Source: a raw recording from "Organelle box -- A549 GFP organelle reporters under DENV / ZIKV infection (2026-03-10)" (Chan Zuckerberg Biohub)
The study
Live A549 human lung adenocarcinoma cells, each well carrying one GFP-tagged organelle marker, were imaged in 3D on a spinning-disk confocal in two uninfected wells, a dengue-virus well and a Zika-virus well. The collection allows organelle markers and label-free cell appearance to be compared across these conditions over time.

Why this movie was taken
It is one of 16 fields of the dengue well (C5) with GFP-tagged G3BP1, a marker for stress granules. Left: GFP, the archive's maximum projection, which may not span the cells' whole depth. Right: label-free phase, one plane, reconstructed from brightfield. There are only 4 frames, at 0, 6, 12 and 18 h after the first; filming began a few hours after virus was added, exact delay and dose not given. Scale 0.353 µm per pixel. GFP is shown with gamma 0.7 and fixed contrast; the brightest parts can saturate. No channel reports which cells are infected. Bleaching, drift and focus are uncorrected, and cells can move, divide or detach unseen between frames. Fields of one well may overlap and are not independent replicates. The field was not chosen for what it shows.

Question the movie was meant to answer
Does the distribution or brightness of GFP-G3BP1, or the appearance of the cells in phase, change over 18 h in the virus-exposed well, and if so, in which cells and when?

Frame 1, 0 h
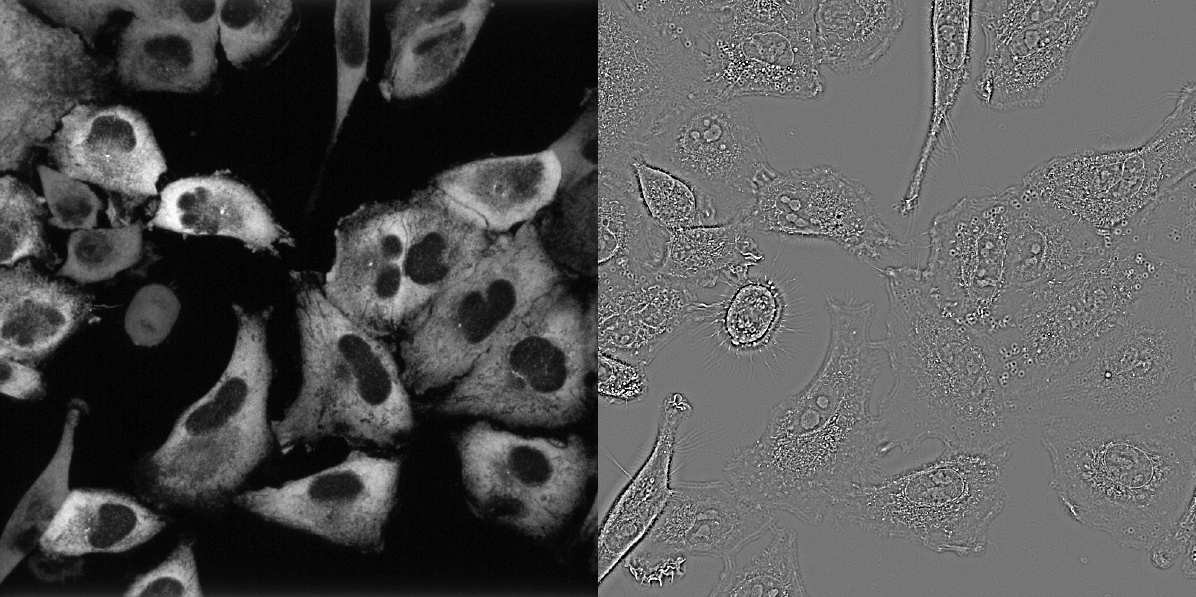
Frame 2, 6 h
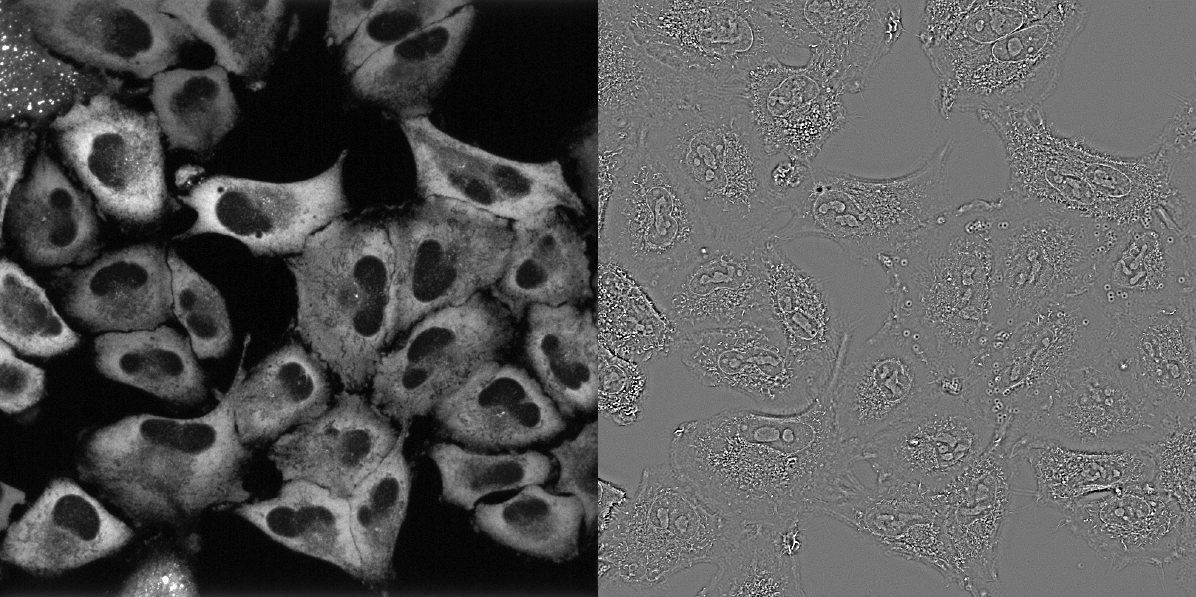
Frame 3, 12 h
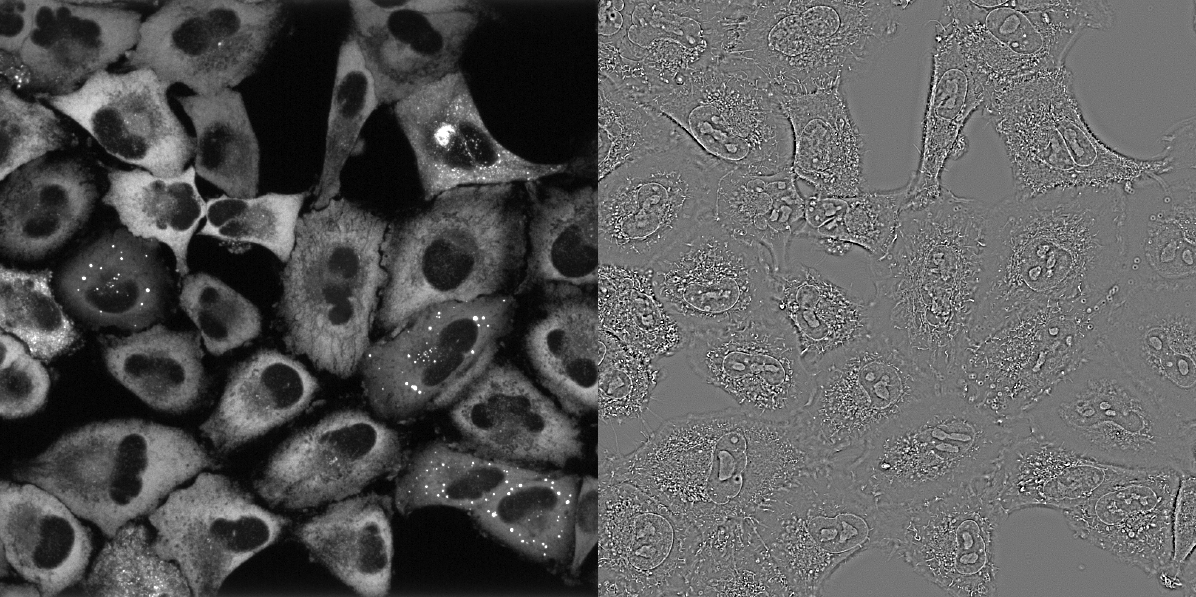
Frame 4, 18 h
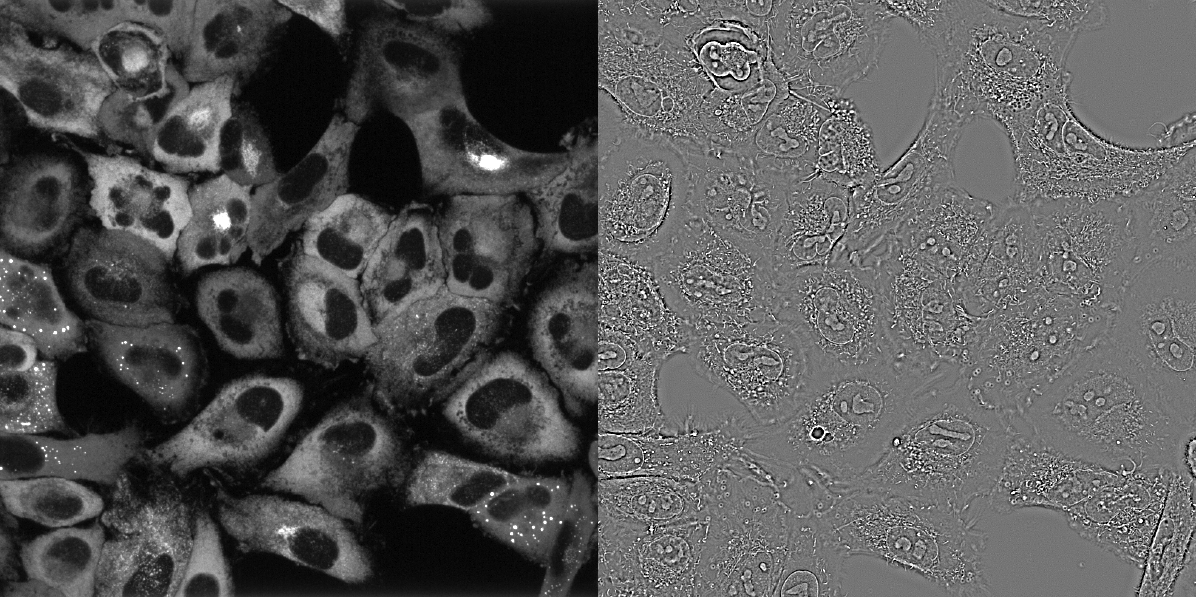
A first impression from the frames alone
Round G3BP1 granules are lost within 6 h in three of four cells, leaving fine specks, while other cells newly assemble them. Seen: four cells are diffuse at 6 h and granular at 12 h. At 18 h three are finely speckled and one still has granules, while a neighbour below the left-of-centre cell, left-edge cells and a thin cell are newly granular. Known: stress granules can cycle with eIF2α phosphorylation, and dengue can suppress them. Inference: the response comes in transient, unsynchronised episodes, and the fine specks may be remnants, nucleation seeds or a different viral RNA-bound state. Six-hour sampling cannot separate one pulse from many cycles.

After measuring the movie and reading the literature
Stress-granule spots fade in some virus-exposed cells
In one dengue-exposed field, three of four cells that had bright round G3BP1 spots at 12 h showed mainly faint fine specks by 18 h (two clearly, one partly by spot count), while other cells were gaining spots, so the spots come and go at different times in different cells; the cause was not tested.

Stress granules are condensates of untranslated mRNA and protein, nucleated by G3BP1, and flaviviruses are usually described as blocking them. Did dengue-exposed A549 cells really gain and then lose them? No file here allows a test of depth, infection, composition or minute-scale cycling, so what follows is behaviour and not cause.

Four cells, diffuse at 6 h, carry round bright granules at 12 h. Position, nuclei and nucleoli in phase let them be followed to 18 h, least surely for the touching pair. Peak contrast then falls by about half in three of four and not in the fourth (0.78 to 0.84). Strong spots go 15 to 2, 18 to 2 and 7 to 3, against 21 to 15 in the fourth; by count the third is a partial loss. Fine specks remain. A neighbour gains nine strong spots meanwhile. The cell that keeps its granules touches one that loses them, so focus or bleaching of the whole frame is not the reason. The projection may miss part of a cell's depth, and a single-cell depth effect remains possible; saturation makes the loss look smaller, not larger.

Strong loss occurs in one traced cell each of another dengue field of the same well (28 to 6) and a Zika field (11 to 0). Over nine hand-picked granular cells, four lose at least 75% of strong spots, two lose part and three keep them. Two uninfected fields have no clusters, and so no turnover to compare.

Several measurements do not fit a simple story. Diffuse GFP rises in one losing cell of this field but not in two. The Zika cell leaves no clear excess of specks. A left-edge cell has specks first and granules later, so 'remnant' is not general. No cell shows a second round. The first reader's claim of unsynchronised, reversible change holds; 'episodes' that repeat do not.

Ordinary stress-granule switching is my choice, inferred from work on PKR-dependent eIF2-alpha phosphorylation in A549 and NS4B-VCP disassembly. RNase L shrinkage is the main rival, and viral-RNA condensates may explain the specks.

The record has no paper. Roth 2017, the nearest I opened, cites 'few sporadically oscillating' granules in dengue-infected Huh7 cells; the cited paper could not be read. What is left as new is small: traced A549 cells, specks after loss, and one case of specks before granules. Imaging every 5-10 min with z-stacks, a viral reporter and RNase L or PKR knockout would decide.

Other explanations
Not exclusive of one another.
1. RNase L remodels granules to small RNase L-dependent bodies (RLBs), about 25%. For: PMC7008361 saw pre-formed granules shrink to RLB size, like A-C. Against: the left-edge cell goes from specks to granules (n = 1); the ZIKV_2 cell leaves no clear specks. In that paper WT A549 formed only RLBs after poly(I:C), so even the 12 h granules could be RLBs. Untested: RNA, PABPC1, RNase L.
2. Viral-RNA condensates or replication sites holding G3BP1 explain the fine specks and juxtanuclear patches, about 20%. For: patches seen in virus movies only. Against: no viral label.
3. Paracrine granules in bystanders (PMC8976915), about 10%. Infected cells are unknown; no direct evidence.
4. Granules moved outside the projected depth, about 12%. For: the projection may not span the cell; mean GFP fell in A (0.135 -> 0.124) and B (0.175 -> 0.155). Against: neighbours and nuclei stay sharp, and specks are resolved in A-C. A per-cell depth effect is not excluded.
5. Bleaching or display scaling, about 2%: D stays saturated, C brightens.
6. Cell exchange, about 5%: nucleolar shapes argue against it for A, B and E, less for C.
7. Imaging stress alone, about 3%: no clusters in the two uninfected fields.

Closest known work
Nearest opened: PMC5225315 (passages), Roth 2017. It says 'we found previously that infection of Huh7 cells with DENV induced few sporadically oscillating SGs', citing Ruggieri 2012. Same: dengue, sporadic granules that come and go. Differs: Huh7; its own staining then found no granules in DENV-infected cells. Left as new: traced A549 cells, fine specks after loss, and one cell with specks before granules.
PMC3873964, Ruggieri 2012 (tried, not in the open collection): known here only by title and through Roth.
PMC7008361 (opened): RNase L shrinks stress granules to RLB size; poly(I:C) and pateamine A, not dengue.
PMC8857493 (opened): NS4B-NPL4-VCP promotes granule disassembly, mainly Japanese encephalitis virus.
PMC10653888 (opened): DENV4 and ZIKV cause PKR-dependent eIF2-alpha phosphorylation in A549; no single-cell granule time course in the passages read.
PMC10830107 (opened): G3BP1 condenses WNV, ZIKV and SARS-CoV-2 RNA; dynamics not found in passages read.
PMC8177694 (opened): RNase L response varies between cells, mRNA export.
PMC13497286 (opened): live granule formation and dissolution with SFV and MHV.
PMC8976915 (opened): paracrine granules in bystanders.
PMC13431589 (opened): 2026 review; DENV and ZIKV described as blocking granules.

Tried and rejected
Whole-field low-threshold counts do not separate granules from normal puncta: uninfected frames carry 83-157 weak spots. A compact bright-spot count within 14 um does: at most 1-4 in eight uninfected frames, 14-32 in the 11 virus frames with visible granules; patches and specks may add to some virus counts. A second cycle in ZIKV_2 was rejected: strong spots 11, 0, 0 at 6, 12, 18 h. Return of GFP to the diffuse pool as proof was rejected: it fails in A and B. Cytoplasmic texture as proof was rejected: it fails in ZIKV_2 at 18 h. DENV_4 was not counted as a repeat of loss, as a juxtanuclear patch could hide or absorb granules.

